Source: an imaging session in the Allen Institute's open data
# A motor cortex neuron wins water with bursts it was already making for free

For two minutes, one neuron in a mouse's motor cortex burst about 14 times a minute, and nothing came of it. Then the experimenters connected that neuron to a water spout, so that its bursts would bring a drink. The cell dropped to about four a minute. Its output recovered in two waves, one after six minutes and one after about twenty. The second brought it close to its unrewarded rate for seven minutes before it fell off again.

Judged from the first rewarded trial, this looks like a neuron acquiring a skill. The minutes beforehand suggest something more modest: the circuit could already produce the required activity, and what varied was mainly how often it did so. The neighbouring cells add a second theme. This patch of cortex switches between a pattern that goes with getting the spout and a pattern that goes with drinking from it, and the rewarded neuron falls quiet during the second. Each success briefly stops the activity that earned it.

All measurements below come from one session in one mouse. Published results are attributed, and proposed mechanisms are marked as interpretations or guesses.

## The circuit and the task

Layer 2/3 of motor cortex is a network of interconnected excitatory and inhibitory neurons. It combines sensory and other long-range input and passes the result to the deeper layers that influence movement. A brain-computer interface gives one of its cells a known job, because the experimenter decides exactly which activity earns reward. In published work on this task, mice raised the chosen cell's activity within tens of trials, while most neighbours changed little (Daie and colleagues, bioRxiv preprint, 2026).

Here, 39 hand-picked cells were followed about 19 times a second, 125 micrometres deep in the primary motor cortex of a 14-week-old female mouse. She carried the calcium indicator jRGECO1a, which in such mice labels mainly excitatory pyramidal neurons (Dana and colleagues, PLoS One, 2018). Her noradrenaline axons had also been targeted with a second indicator, but the signals described here have the size and individuality of cortical cell bodies and are treated as such.

Each trial began with a sound cue and the spout out of reach. When the controlling cell was brighter than a fixed threshold, the spout stepped forward, about 0.15 seconds later. Nine steps, roughly 6 millimetres, within ten seconds made water available for a lick. The tongue could usually touch the spout after six steps, so the mouse sometimes licked a spout that was still dry.

Activity is given as a percentage of each cell's resting fluorescence. A burst means a rise of more than 50%. The rewarded cell's typical burst doubled its brightness and lasted one second.

## Two cells went quiet when they were given control

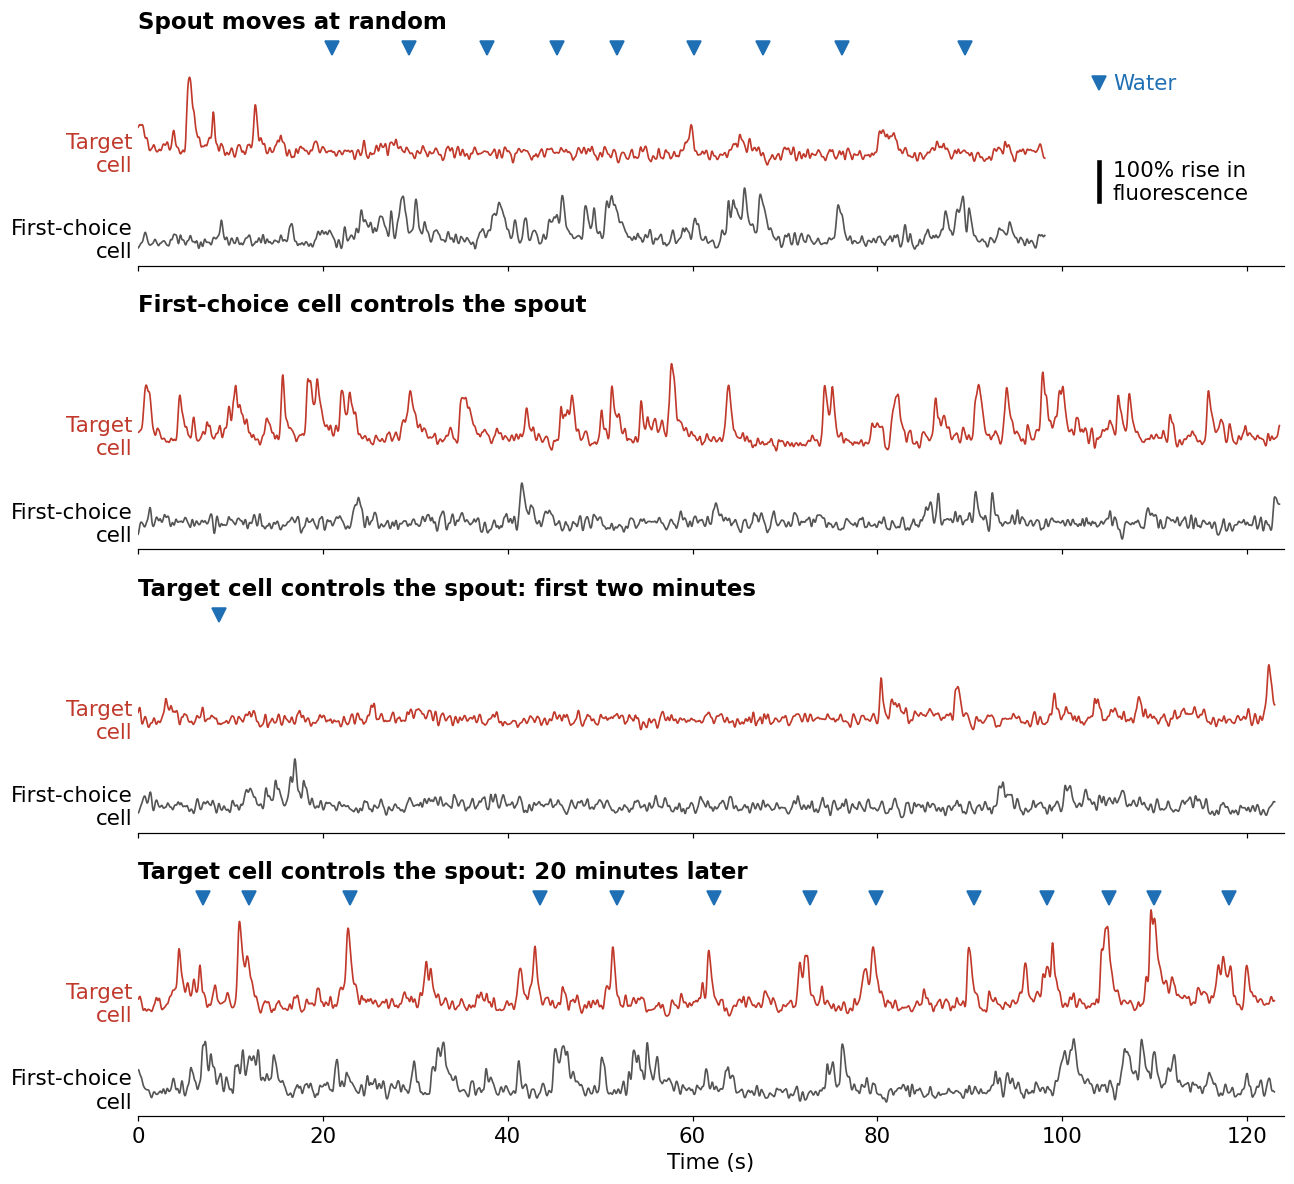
The session had three parts. First the spout moved at random, and 9 of 11 trials delivered water. One neuron, the first-choice cell, was busy during this period, with 11.6 bursts a minute. Seven minutes later it was given control of the spout and burst only 3.9 times a minute. In 11 trials the spout never came within reach, and the mouse got nothing.

A second neuron, here called the target, did the opposite. It burst 4.9 times a minute while water was flowing and 14.1 times a minute during the dry spell. Had it been in control then, it would have won an estimated 10 of those 11 trials, even allowing for a brighter image at the time. The estimate uses a rule linking brightness to spout travel that reproduces 92% of the outcomes in the main run.

Less than two minutes later the target was given control, which it kept for 183 trials over 32 minutes. In the first 30 trials it burst only 4.2 times a minute and won five rewards.

The first-choice cell's failure has a plausible explanation. It peaked when the spout arrived and, later in the session, again during drinking, when it ran 24% above its average. A cell driven by the consequences of success is poorly placed to produce the first success.

Licking also explains much of the target's low rate in the random block, where it burst about 2 times a minute around licks and 10 times a minute otherwise. Its collapse at the start of conditioning is harder to explain, because it was quiet even without licking. The dry spell may have been an unusually busy two minutes, or the mouse's state may have changed between blocks. Either way, this neuron's output varied more than threefold before conditioning could have had much effect.

## The target's output rose and fell twice

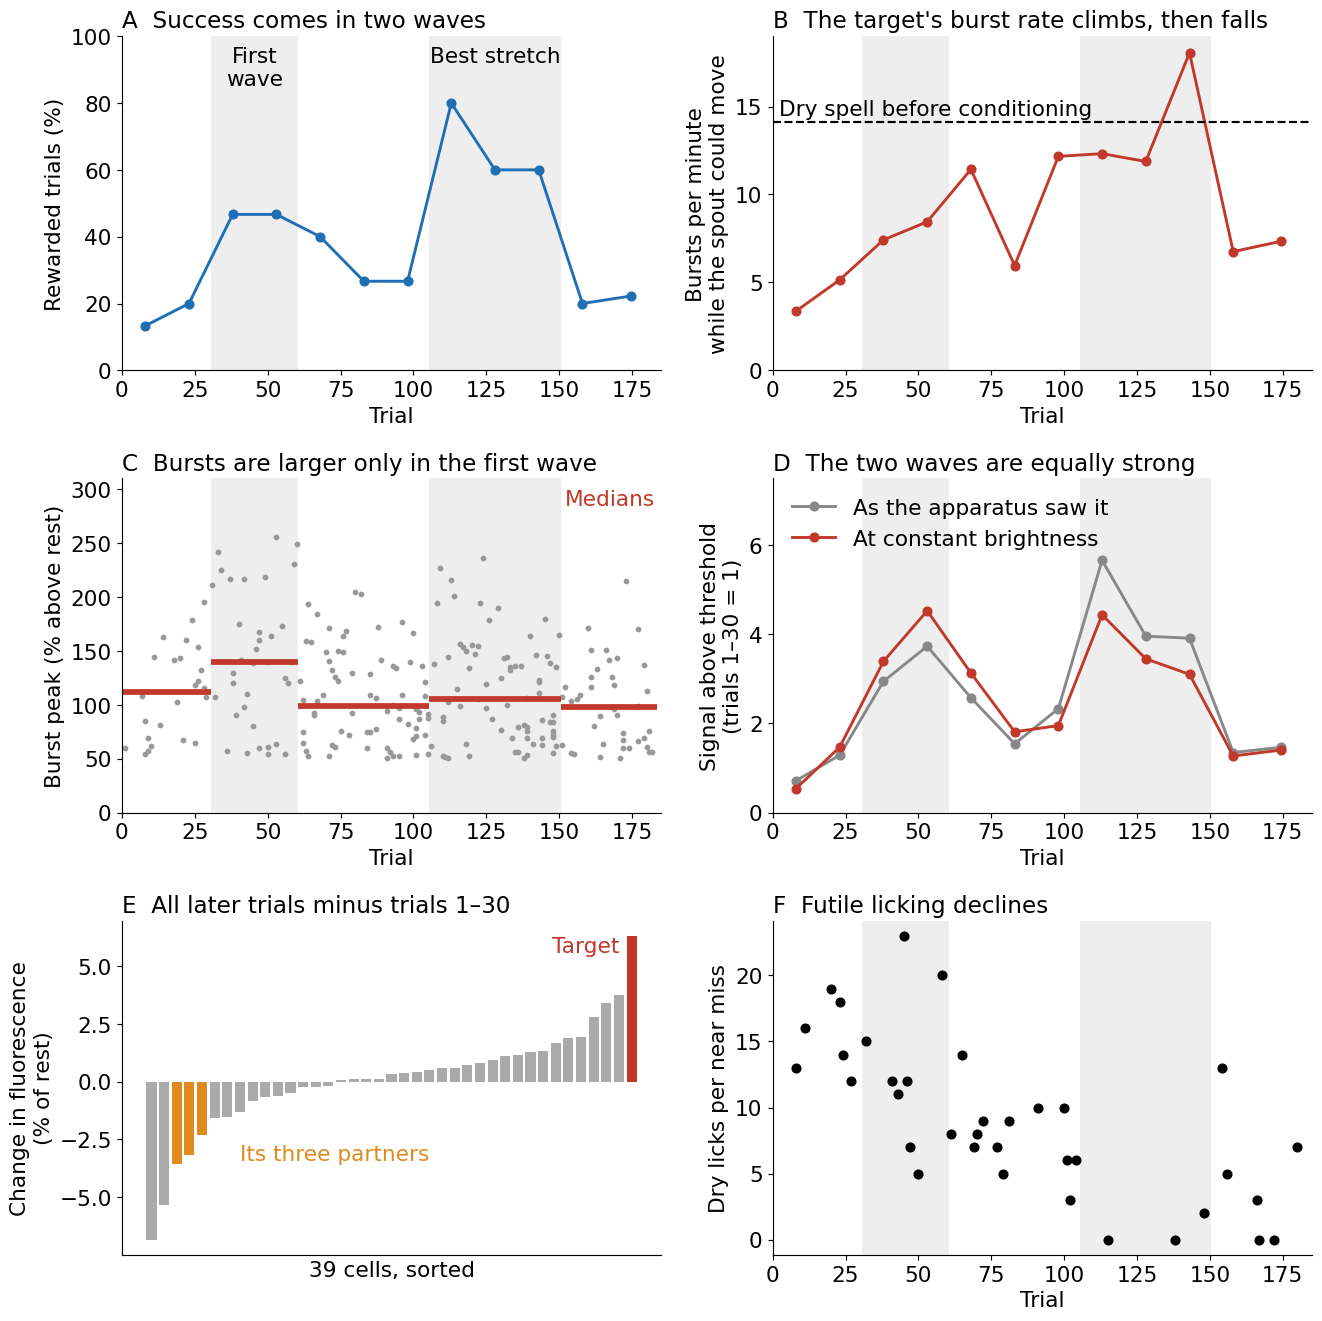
The target won 70 of the 183 trials. Success rose from 17% in the first 30 trials to 47% in the next 30, then sagged to 31%. It reached 67% in trials 106 to 150 and fell to 21% in the last 33. Both waves, shaded in the figure, were picked by eye, but shuffled trial orders matched the best stretch less than once in a thousand tries.

While the spout was free to move, the target's burst rate climbed from 4.0 a minute early on to about 8 in the first wave and 13.7 in the best stretch, close to its rate in the dry spell. Over the first 150 trials, the climb had a rank correlation of 0.90 across ten-trial blocks. The bursts grew only temporarily: their median peak was 109% early, about 140% in the first wave and 107% in the best stretch. One good burst was often enough. On a typical successful trial, eight steps came in the final second of travel.

Optical drift favoured the second wave. The target's resting image was about 10% brighter then than in the first, apparently because the focus had been reset. As the apparatus saw it, the cell's above-threshold signal was 3.3 times its early level in the first wave and 4.4 times in the second. At constant brightness the figures were 3.9 and 3.6. So the cell had made its full gain within about ten minutes, and neither wave matched the dry spell's fivefold level.

The gain was fairly selective. While the spout could move, the target's mean fluorescence rose by 9.4 percentage points between the early and best periods. The next largest rise was 3.4 points, and the median cell fell by 1.3. Choosing the period by the target's own success flatters this comparison, and in the first wave two other cells rose as much. Over all trials after the first 30, the target still led, with about 6 points against 4 for the runner-up and none for the median cell. A general excitation of the field does not explain it.

Behaviour changed too. On near misses, when the spout stopped within reach but short of water, the mouse made a median of 13.5 dry licks in the first 60 trials and only 2 after trial 105. She may have learned which spout position pays, or simply grown less thirsty. Waning thirst could also explain the final decline, when licks in the two seconds after water had fallen from 11.6 to 9.1. Against complete disengagement, she still typically collected water within 0.13 seconds.

One interpretation is that reward made the circuit enter an existing burst state more often, without lastingly strengthening the burst itself. But no cell was followed under a matched unrewarded schedule, and success showed no overall trend across all 183 trials. A slow change of state that particularly affects this cell remains a real alternative to learning.

## The target had partners but no clear leader

A few cells rose with the target. Across 106 bursts that followed a period without licking or spout movement, three to five of the other 38 cells were already elevated in the burst's first quarter second. The three most reliable, called its partners here, rose by 10 to 27 percentage points. Their moment-to-moment correlations with the target were 0.22 to 0.32, against 0.03 for the typical cell.

Conditioning did not create this grouping. The same three had correlations of 0.26 to 0.41 with the target during the earlier dry spell. Nor did they keep pace with it: by the best stretch their mean activity had fallen by 2 to 9 points. Reward apparently did not turn up the group as a whole.

Daie and colleagues found that learning this task alters the connections of neurons active before the trial, rerouting preparatory activity towards the conditioned cell. No clear forerunner appeared in this small sample. Two partners crept upward in the 0.7 seconds before a burst, but the rise was marginal given the number of cells examined. Shared input, perhaps tied to an unrecorded movement, is the simplest explanation for the group.

## Most of the sequence around a reward follows the spout

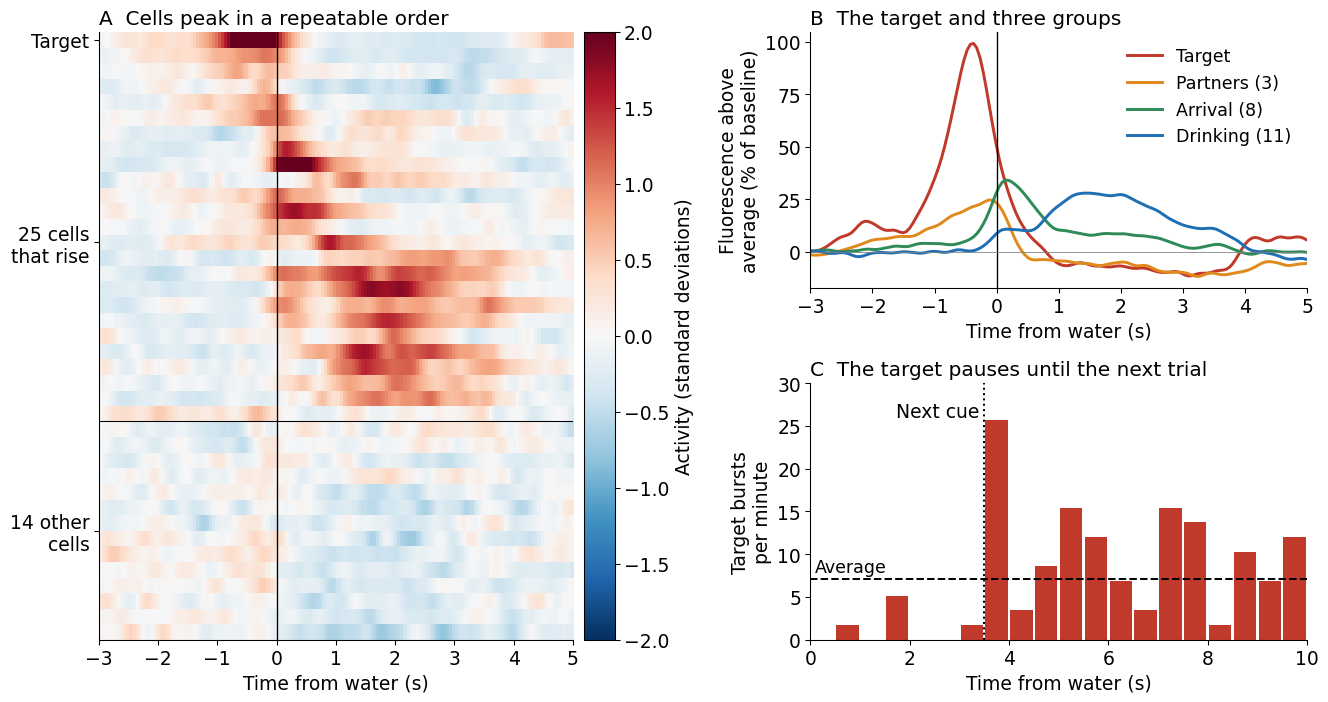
Around each reward, 25 of the 39 cells rose reliably, and they peaked in a repeatable order. The heat map is sorted on half the rewards and shows the other half; peak times in the two halves had a rank correlation of 0.72.

The target peaked 0.4 seconds before water and its partners 0.1 seconds before. Eight arrival cells, including the first-choice cell, peaked together just after the water-triggering lick, at about 0.15 seconds. Eleven drinking cells followed, with individual peaks from 0.9 to 2.2 seconds. Thirteen cells dimmed during drinking, by 2 to 11 points. Because the cells were hand-picked, these proportions are not a census of the layer.

It is tempting to see a chain in which the target excites the next cells in line. Two comparisons argue against that. When a burst left the spout within reach, the arrival cells rose by 25 points. When it did not, they rose by only 3. More than half of that gap remained after allowing for burst size.

Also, eight of the nine rewards in the random block came with no rise in the target. That block's rewards nevertheless evoked much the same drinking pattern across the other 38 cells, with a correlation of 0.76 between the two conditions.

The likely route from the target to these later cells therefore runs through the outside world: the burst moves the spout, the mouse senses it and licks, and the cortex responds. Lick-related neurons are known to be common in mouse motor cortex (Ottenheimer and colleagues, eLife, 2023).

The brain shifted by about 0.6 micrometres during drinking. All 17 cells that brightened and all 13 that dimmed in that period still did so after allowing for measured motion. The smallest dips could nonetheless reflect surrounding tissue or blood flow.

## The target pauses during drinking and restarts with the next trial

In the three seconds after each of the 70 rewards, the target began just four bursts in total. About 25 would be expected by chance.

Exhaustion after a large burst does not explain the pause. From half a second to three seconds after water, the target burst 1.4 times a minute. At the same delay after 59 unrewarded bursts of nearly the same size, it burst 8.1 times a minute.

Licking without water went with a weaker slowing. In the second after a lick at a dry spout, the target burst about 5 times a minute, against 9 when the mouse was not licking. The licking state may recruit local inhibition or withdraw the input that drives the target. Inhibitory cells were not identified, so both are guesses.

The pause ended sharply. About 3.5 seconds after water, the spout had just withdrawn and the next cue sounded. Within half a second the target burst on 15 of 70 trials, or 21%, at least twice as often as after a failure. That head start was fleeting. Over the first full second the difference was unreliable, and over two seconds the cell's mean fluorescence was about the same after either outcome.

After failures the cue had no detectable effect on the target's mean fluorescence, and across all trials first bursts were spread through the ten seconds available. So the cell showed no general cue response. Its early bursts look more like release from suppression as the spout leaves and drinking ends. The fixed timing makes it impossible to separate spout withdrawal, the sound and simple elapsed time.

Since licking goes with fewer bursts in the target, the decline in futile licking might have produced the apparent learning. It accounts for little of it. Counting only moments with no lick in the previous 2.5 seconds, the burst rate still rose from 4.5 to 12.7 a minute.

## Partners and drinking cells tell wet licking from dry

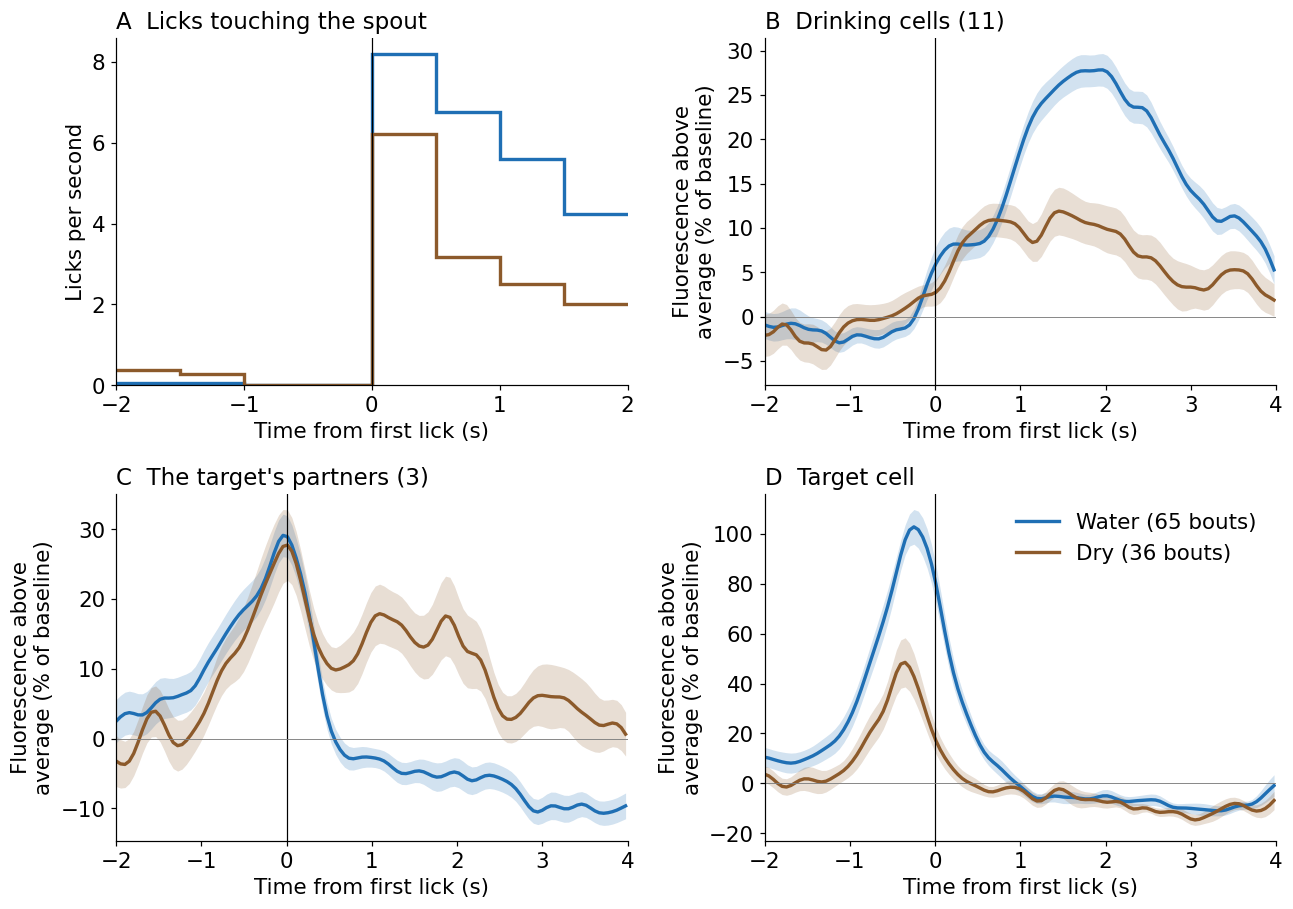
Near misses provide a natural experiment: 36 sustained bouts of dry licking can be compared with 65 bouts that promptly found water. The shading in the figure shows standard errors.

The partners rose almost identically up to the first lick in both cases. About half a second later the two conditions diverged. With water, the partners fell to 4 points below their average over the next second and a half. Without it, they stayed 15 points above. The drinking cells went the other way, running 21 points above average with water and 11 without. The target was quiet in both cases, although a further large burst could have turned a dry bout into a rewarded one.

The partners thus behave as though they mark an attempt still in progress, which ends when water arrives. That is an interpretation, but a related distinction is known elsewhere: motor cortex axons in the striatum can be selective for rewarded or unrewarded movements (Sheng and colleagues, Nature, 2025).

Movement is the main rival. Rewarded bouts contained more licks, a median of 13 against 7 in two seconds, and tended to come later in the session. Allowing for lick count, session time and brain motion left a difference of about 14 points in each group, clear for the drinking cells but borderline for the partners. Only a few individual cells passed that stricter test, and the drinking cells were originally picked for their response on rewarded trials. Reaching for a distant spout also differs from lapping and swallowing. These cells distinguish the two situations, but they need not represent reward value.

## The drinking response shrinks as rewards repeat

The drinking cells also reflected the previous trial. They rose 27 points above average for the 41 rewards that did not follow a success, and 18 points for the 29 that did, although the mouse licked almost equally, 11.1 against 10.8 times in two seconds. Part of that gap is a slow decline: the response faded by about a third over the session, and back-to-back rewards mostly came late. Allowing for session time and the local rate of rewards left about 6 points (p = 0.02). Three of the eleven cells carried most of the effect.

Adaptation of the inputs that signal water in the mouth could produce this. So could a smaller response to a less surprising reward. The session cannot tell these apart.

Little else carried over. The other cells' activity distinguished a previous success from a failure well in the first second of a new trial, scoring 0.89 on held-out trials where 0.5 is chance and 1 is perfect. One second later the score was 0.62, barely above shuffled data, as expected if the signal were mostly the tail of drinking. The target won 41% of trials after a success and 36% after a failure, an unreliable difference.

## What this session suggests

The rewarded neuron was embedded in a circuit already occupied with getting and drinking water. It shared activity with a few cells beforehand, fell nearly silent during drinking, and often restarted as the spout went away. Conditioning coincided with two temporary rises in its output, both within a range the cell had already shown unaided.

Pupil size, body movement and noradrenaline activity were not available, so the state that set this output is unknown. The practical lesson is that a neuron's starting level is itself a moving quantity. Measured from the start of conditioning, this cell tripled its bursting. Measured from a few minutes earlier, it at best got back to where it had been.

